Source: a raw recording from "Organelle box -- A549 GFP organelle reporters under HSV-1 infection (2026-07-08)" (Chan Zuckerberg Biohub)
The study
Live human A549 lung adenocarcinoma cells, each well carrying one GFP-tagged organelle marker, are left uninfected or infected with mCherry-tagged herpes simplex virus 1 (HSV-1) at MOI 3 and imaged by spinning-disk confocal.

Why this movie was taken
It is one field of a systematic collection comparing organelles in infected and uninfected cells, not chosen for any event. For this marker there are 32 infected fields (wells B4, C4) and 18 uninfected fields (A4, D4); this one is infected, well B4. Top left: GFP-PEX3 (peroxisomes), a maximum projection that may not span the cells' whole depth. The others show one plane each: top right, label-free phase; bottom left, viral mCherry, which fills infected cells; bottom right, Hoechst (DNA). Seven frames, at 0, 3, 6, 9, 12, 15 and 18 h after virus was added; 0.351 µm per pixel. Cells can move, divide or detach unseen between frames. Contrast is fixed, gamma 0.7, and the brightest parts can saturate; bleaching, drift and focus are uncorrected. Fields of one well may overlap.

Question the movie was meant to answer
Over 18 h after virus addition, do the peroxisome signal, cell shape, nuclei and viral mCherry change, and if so when and in which cells?

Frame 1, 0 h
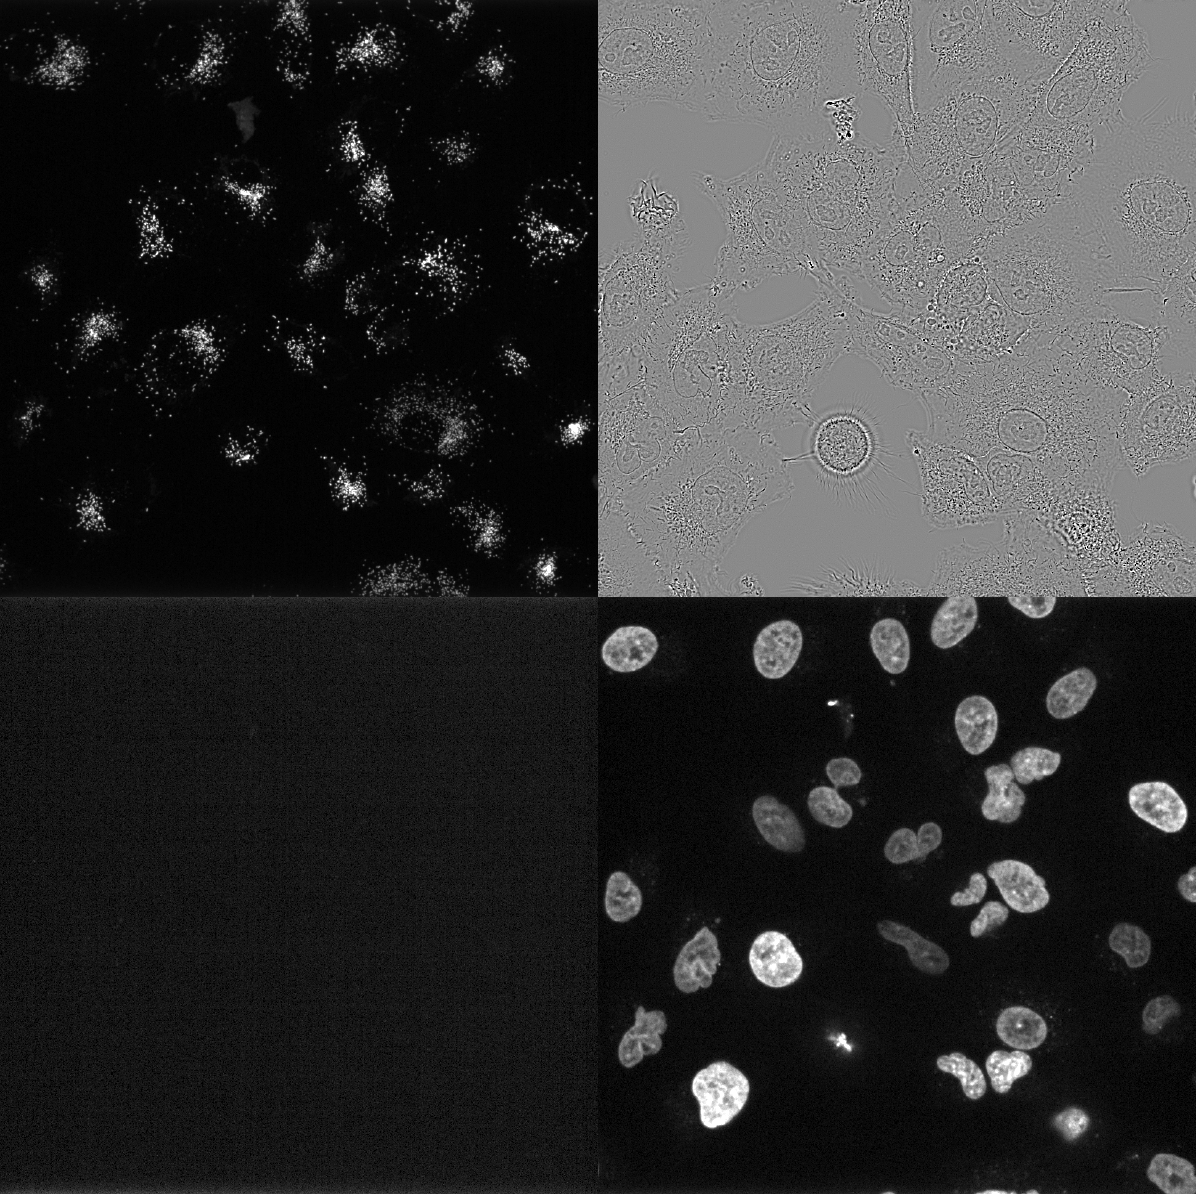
These A549 lung carcinoma cells are still in their pre-infection state, with no viral gene expression detectable. The mCherry panel shows only camera background, as expected at 0 h, because virus must first enter, send its capsids along microtubules to the nucleus and express its genes before the reporter can accumulate.

GFP-PEX3 sits in the peroxisomal membrane, where PEX3 docks PEX19 to bring in membrane proteins. Peroxisomes break down very-long-chain fatty acids, make plasmalogen precursors, handle peroxide and host the antiviral adaptor MAVS. In other work, herpesviruses increase peroxisome number and plasmalogen synthesis, so the experiment asks whether the organelle changes as HSV-1 takes over the cell.

In most cells peroxisomes are discrete puncta, densest beside the nucleus and sparser outward, probably reflecting microtubules converging near the centrosome. Marker brightness differs between cells, so each cell is best compared with itself. Cells are flat and spread in a patchy layer. Nuclei have textured chromatin, and several are lobed or paired, so irregular nuclei here predate any viral effect. One rounded cell, held by fine retraction fibres, has compact, bright chromosomes and is probably in mitosis, so rounding alone will not prove infection. A small DNA-containing fragment with diffuse signal is probably a dead-cell remnant.

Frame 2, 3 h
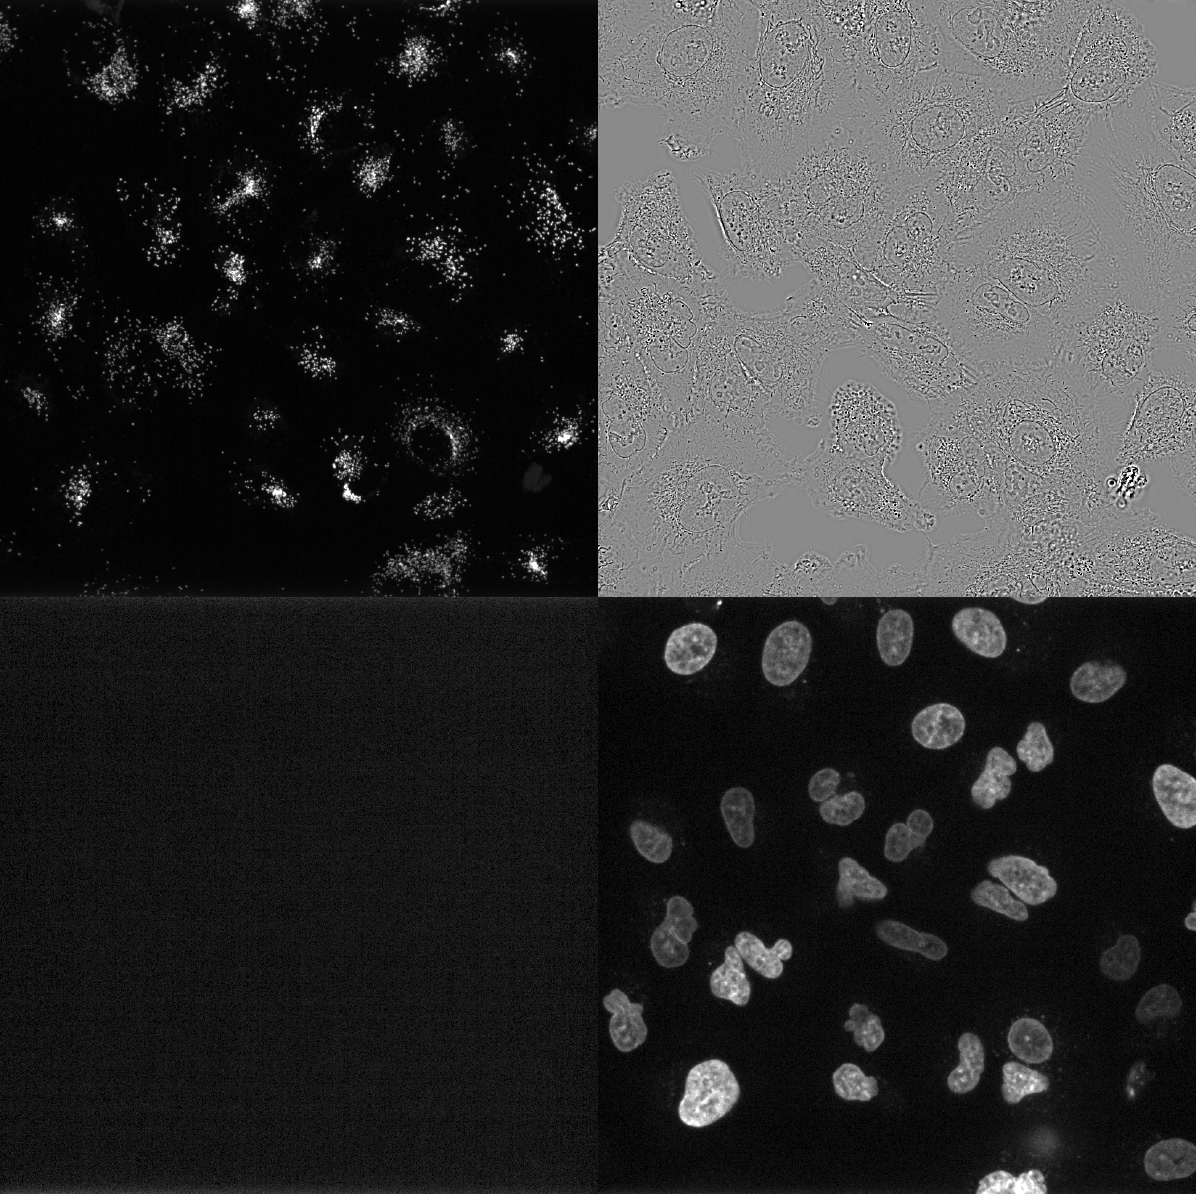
The cells are still growing and dividing normally, and no viral reporter is detectable. The mCherry panel remains at background. At 3 h this doesn't rule out infection, because capsids may already have reached nuclei while too little mature mCherry has accumulated to see.

The earlier mitosis reading holds up. The rounded cell has been replaced by two adjoining, respreading cells, each with a small, lobed nucleus of decondensed chromatin, as expected soon after nuclear envelopes reform. Both daughters carry GFP-PEX3 puncta, so peroxisomes were shared out. They are inherited as existing organelles, and dispersal through the mitotic cytoplasm usually gives each daughter some. A second division probably went unseen: where one large, bright nucleus lay, two smaller ones now sit side by side, flanked by two peroxisome groups.

Elsewhere peroxisomes remain punctate and mostly juxtanuclear, and a large cell still has them ringing its nucleus. Cells have shifted within the layer but stay flat, so neither cell rounding nor a shared peroxisome response is evident.

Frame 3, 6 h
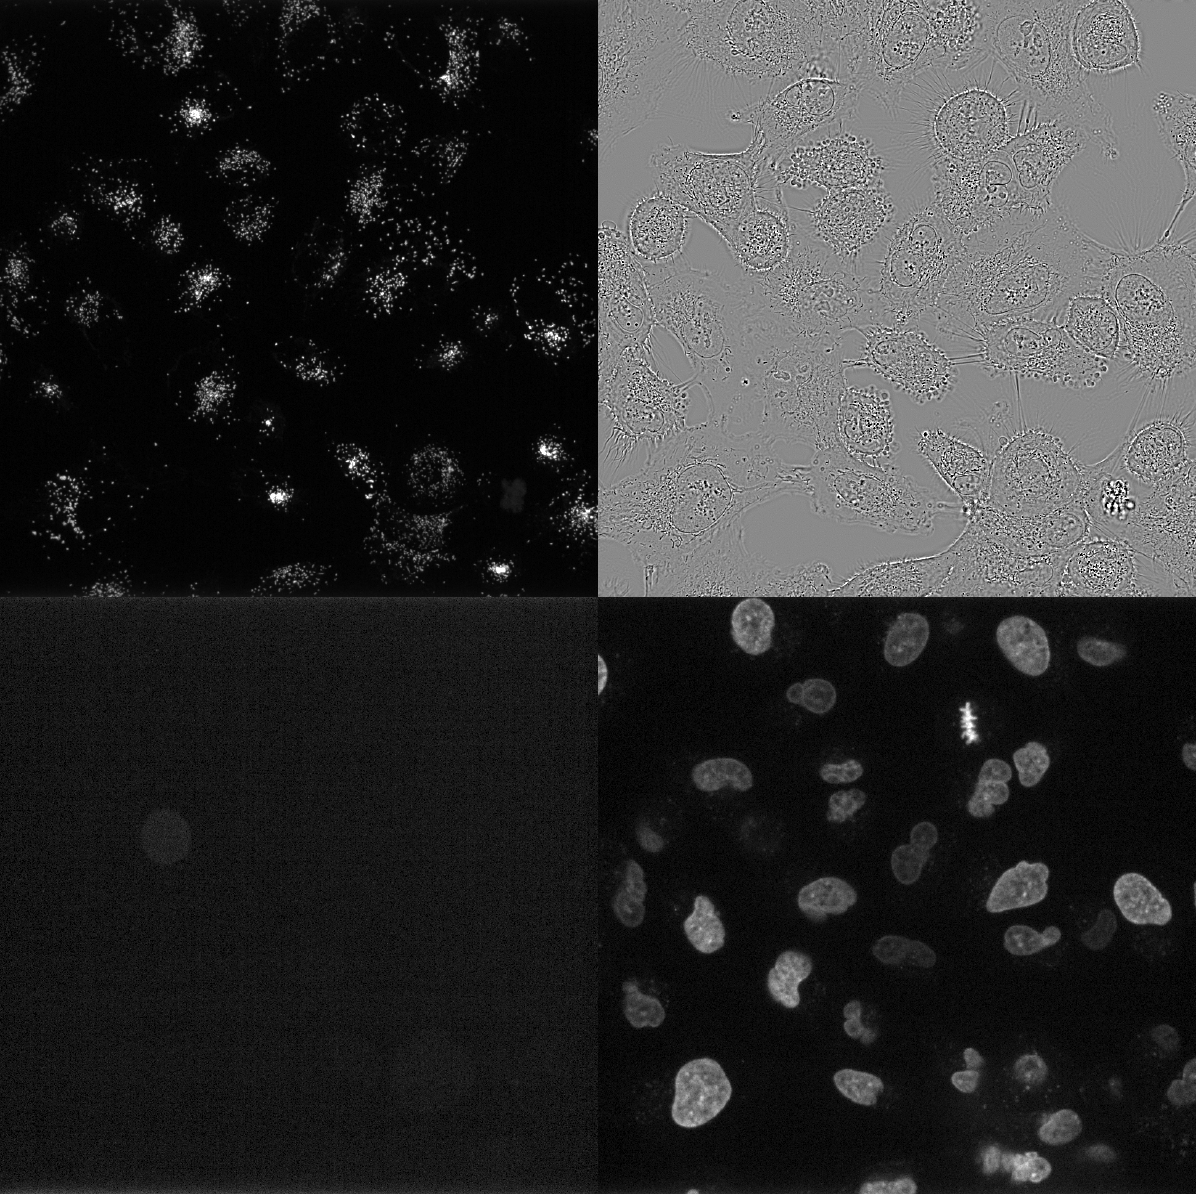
Infection now shows itself: one rounded cell has just enough viral mCherry to rise above background, filling the cell as a faint disc. A large, retracting cell with peroxisomes around its nucleus has a weaker trace, just above background.

Cell shape has changed far more widely than the reporter. Several cells have rounded, others have shrunk onto retraction fibres, and gaps have opened in the layer. Three uninfected fields stay flat and well spread at this time, so ordinary culture stress is an unlikely cause. Contact with virus probably drives the contraction, some of it in cells infected ahead of visible mCherry. In other work alphaherpesvirus US3 kinases reorganise actin (PMC5086611) and HSV-1 ICP0 dismantles microtubules (PMC2882321), but neither is labelled here. One round cell is different: its chromosomes form an edge-on metaphase plate, so it is dividing. Most other round cells have dim, blurred nuclei without condensed chromosomes, probably because rounding lifted them out of the single Hoechst plane rather than because DNA was lost.

Peroxisomes remain punctate, including in the mCherry-positive cell, and are scattered through the metaphase cell. Tight clusters in some contracted cells may simply reflect less spread cytoplasm.

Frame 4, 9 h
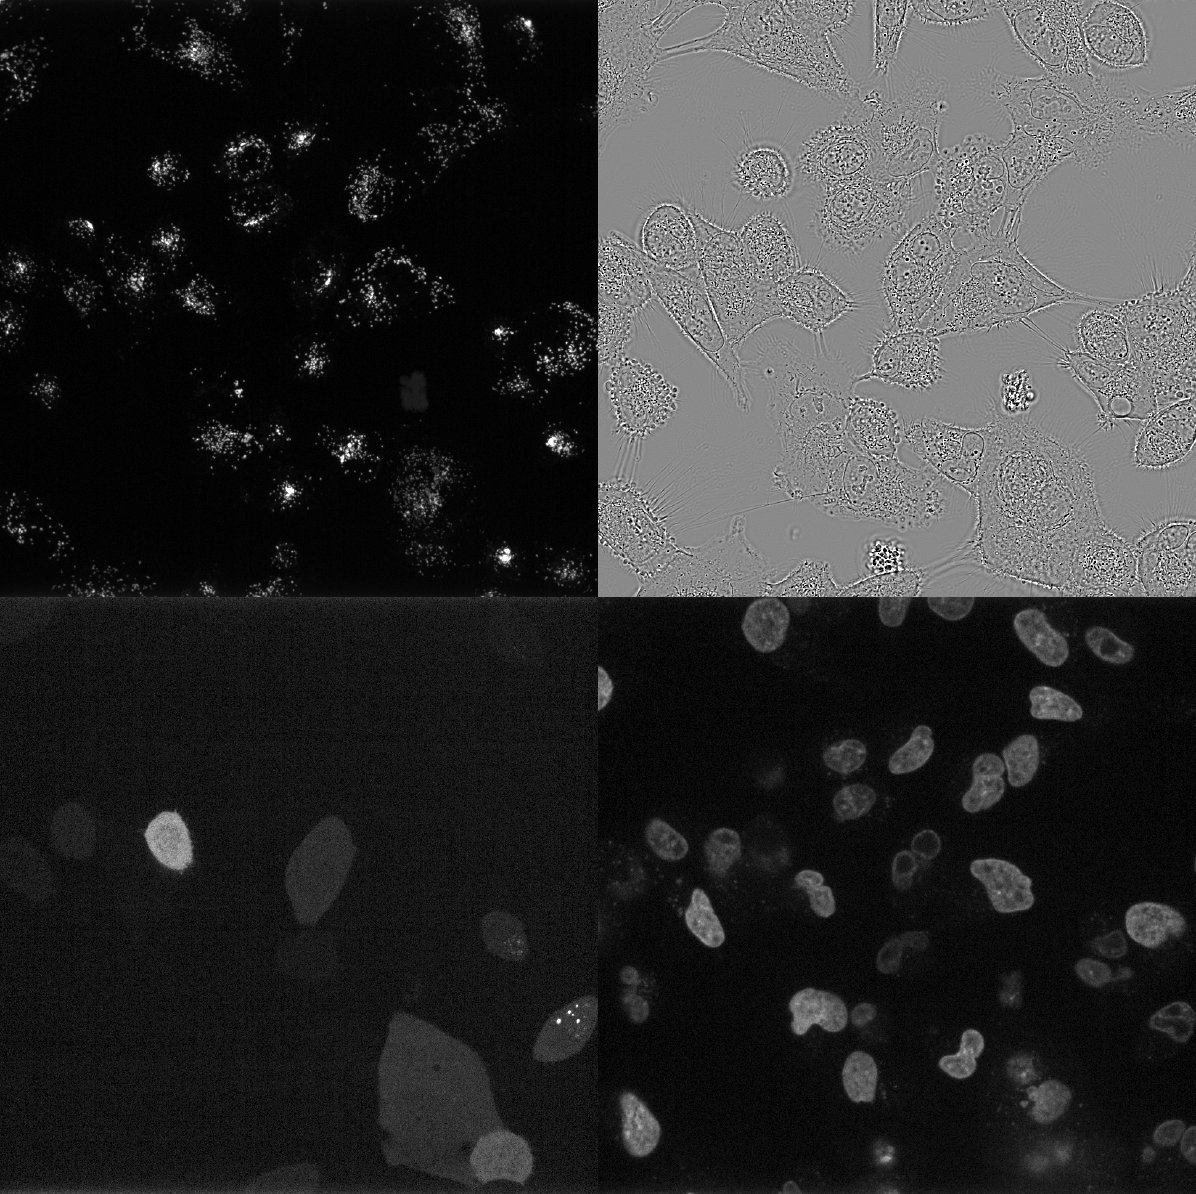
Viral gene expression has spread and, in some cells, the nucleus is being remodelled. The first mCherry-positive cell is now far brighter, the large cell's trace has become clear, and several more cells glow at different levels, so infection is asynchronous.

In the elongated mCherry-positive cell, a two-lobed nucleus evenly filled with DNA at 6 h is now two hollow rings. Similar hollows appear in other mCherry-positive cells, while most negative nuclei stay textured. This fits HSV-1 replication compartments expanding and pushing host chromatin to the nuclear edge, as in other cells (PMC6832731), though no replication protein is labelled. Bright mCherry foci lie over the hollow nucleus of one such cell, and a dimmer positive cell nearby has smaller ones, possibly sites of viral protein assembly.

Within this field, contraction does not predict which cell has the reporter: two contracted, mCherry-negative neighbours have respread, while the large infected cell stays flat. A new shrunken body with fragmented DNA is probably a dead cell, without visible mCherry.

Peroxisomes remain punctate. Several infected cells have tight clusters, the large one keeps them dispersed, and in the respreading pair they now line the nuclei, so no uniform arrangement is evident.

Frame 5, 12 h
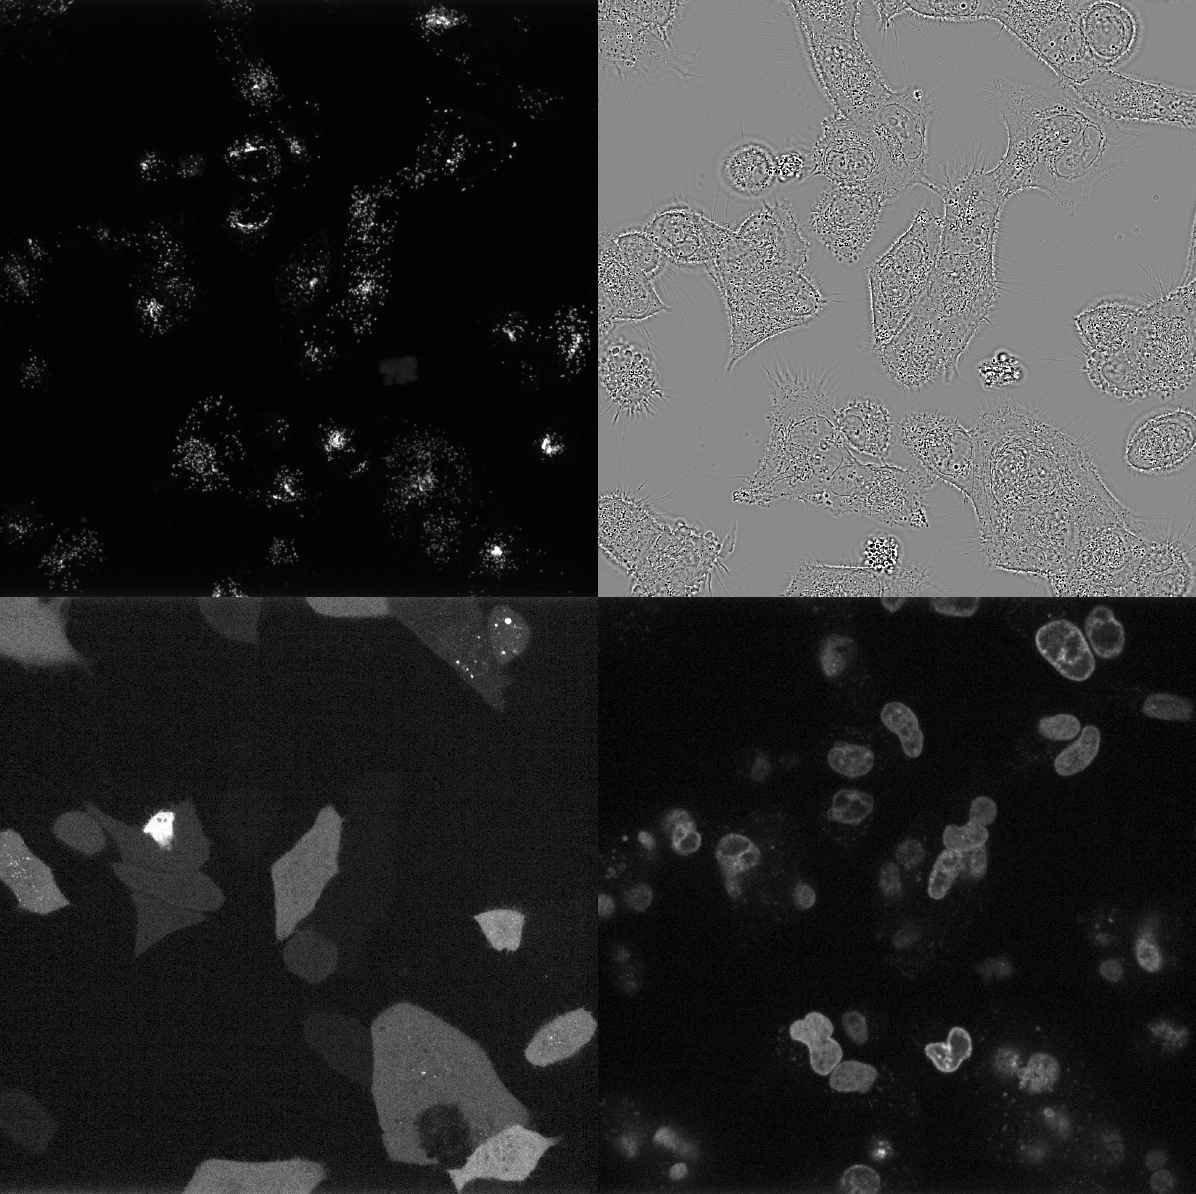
Infection is now widespread, and more nuclei show the remodelling seen at 9 h. Roughly half the cells have visible mCherry, from faint to saturated, so viral gene expression remains asynchronous. The cells around the first, brightest cell are now faintly positive, as is a large elongated cell, barely. They could be slower first-round infections or early spread; in fibroblasts new HSV-1 is made from about 6 h and later waves of infection follow (PMC6570482).

Several newly positive cells had textured nuclei at 9 h and now have DNA squeezed into rims and strands around dark compartments. A cell with strong mCherry foci already had a hollow nucleus at 9 h, when its mCherry was barely a trace. Two stacked cells have similar but milder cavities, the upper with mCherry at background and the lower with a bare trace, so remodelling may precede detectable reporter.

Shape still tracks infection poorly: the bright round cell beside the large one has become angular and spread, while the brightest cell has contracted. A fresh granular remnant without mCherry suggests another death.

Peroxisomes remain punctate, clustered in some infected cells and dispersed in others. GFP-PEX3 signal per area of cell has fallen to about two-thirds of its 0 h value, against 85–96% in uninfected fields, while puncta per area have hardly changed.

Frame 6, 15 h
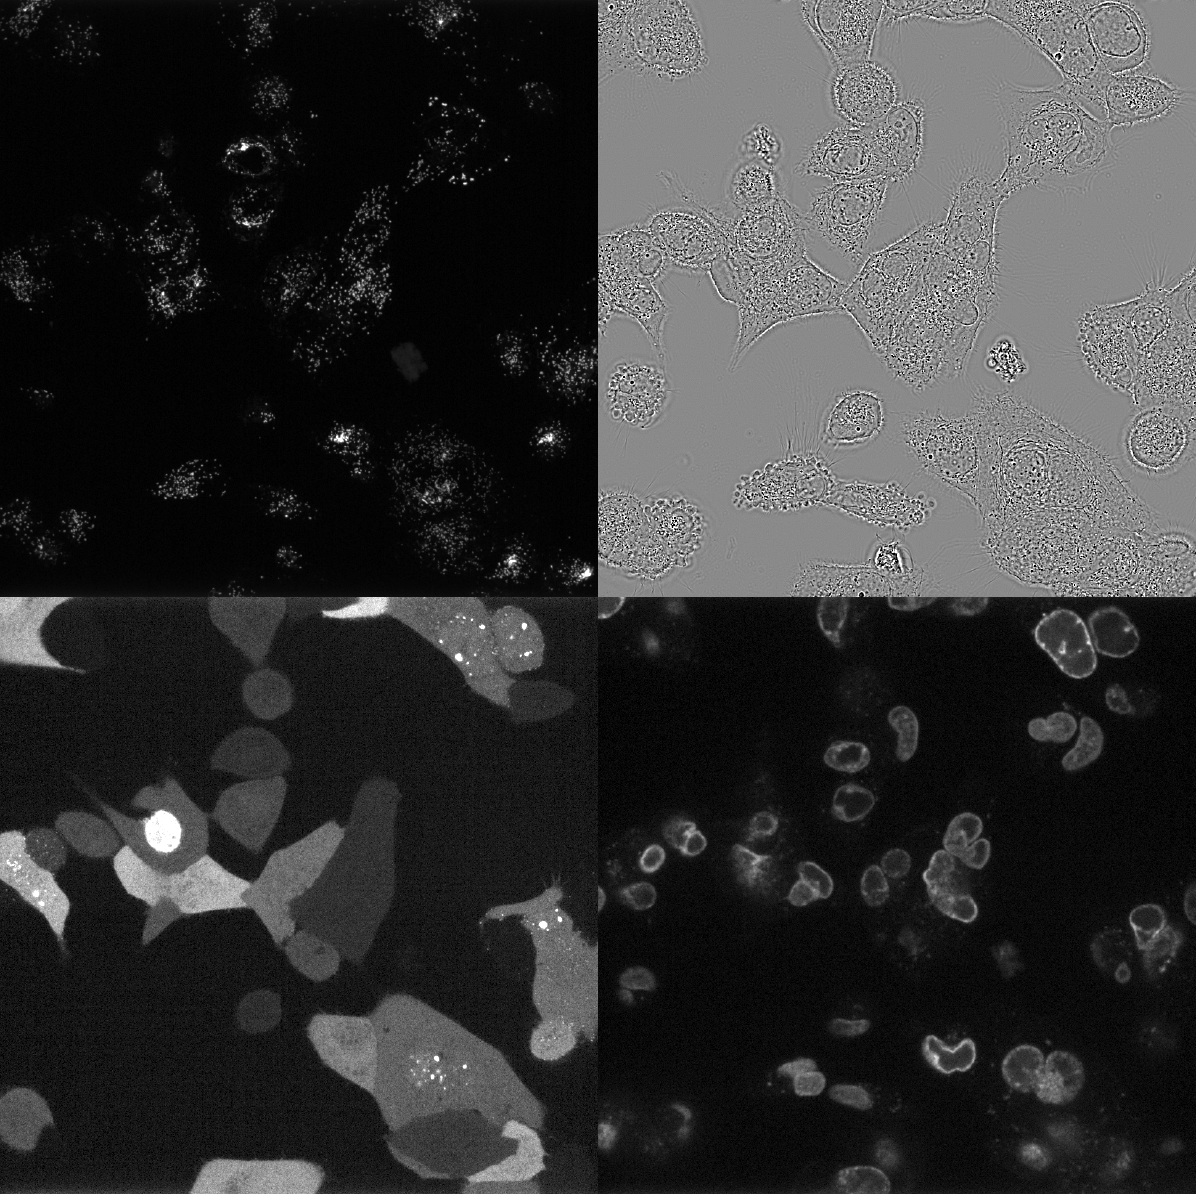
Most cells in the layer now make viral protein. A chain of cells at or near background at 12 h is now plainly positive, the large elongated cell has risen from a bare trace, and neighbours of the first infected cell have brightened sharply. Delayed first-round infection and spread to neighbours could both contribute. The 12 h inference gains support: the upper stacked cell, with nuclear cavities but no reporter at 12 h, is now positive, with DNA at the nuclear rim. The first infected cell is now a saturated round body over or inside a dimmer neighbour.

Remodelling has advanced. Two large nuclei have lost most internal DNA strands, leaving thin rims, and mCherry foci over the large cell's nuclei have multiplied from about 3 to 18, perhaps where tagged viral protein concentrates.

Not all damage follows the reporter: two adjoining mCherry-negative cells have contracted and blebbed, with smaller nuclei, suggesting injury or infection stalled before reporter expression.

Peroxisome clusters have loosened in several infected cells but persist in others. One negative cell has fewer, coarser puncta, so that change cannot be tied to visible infection.

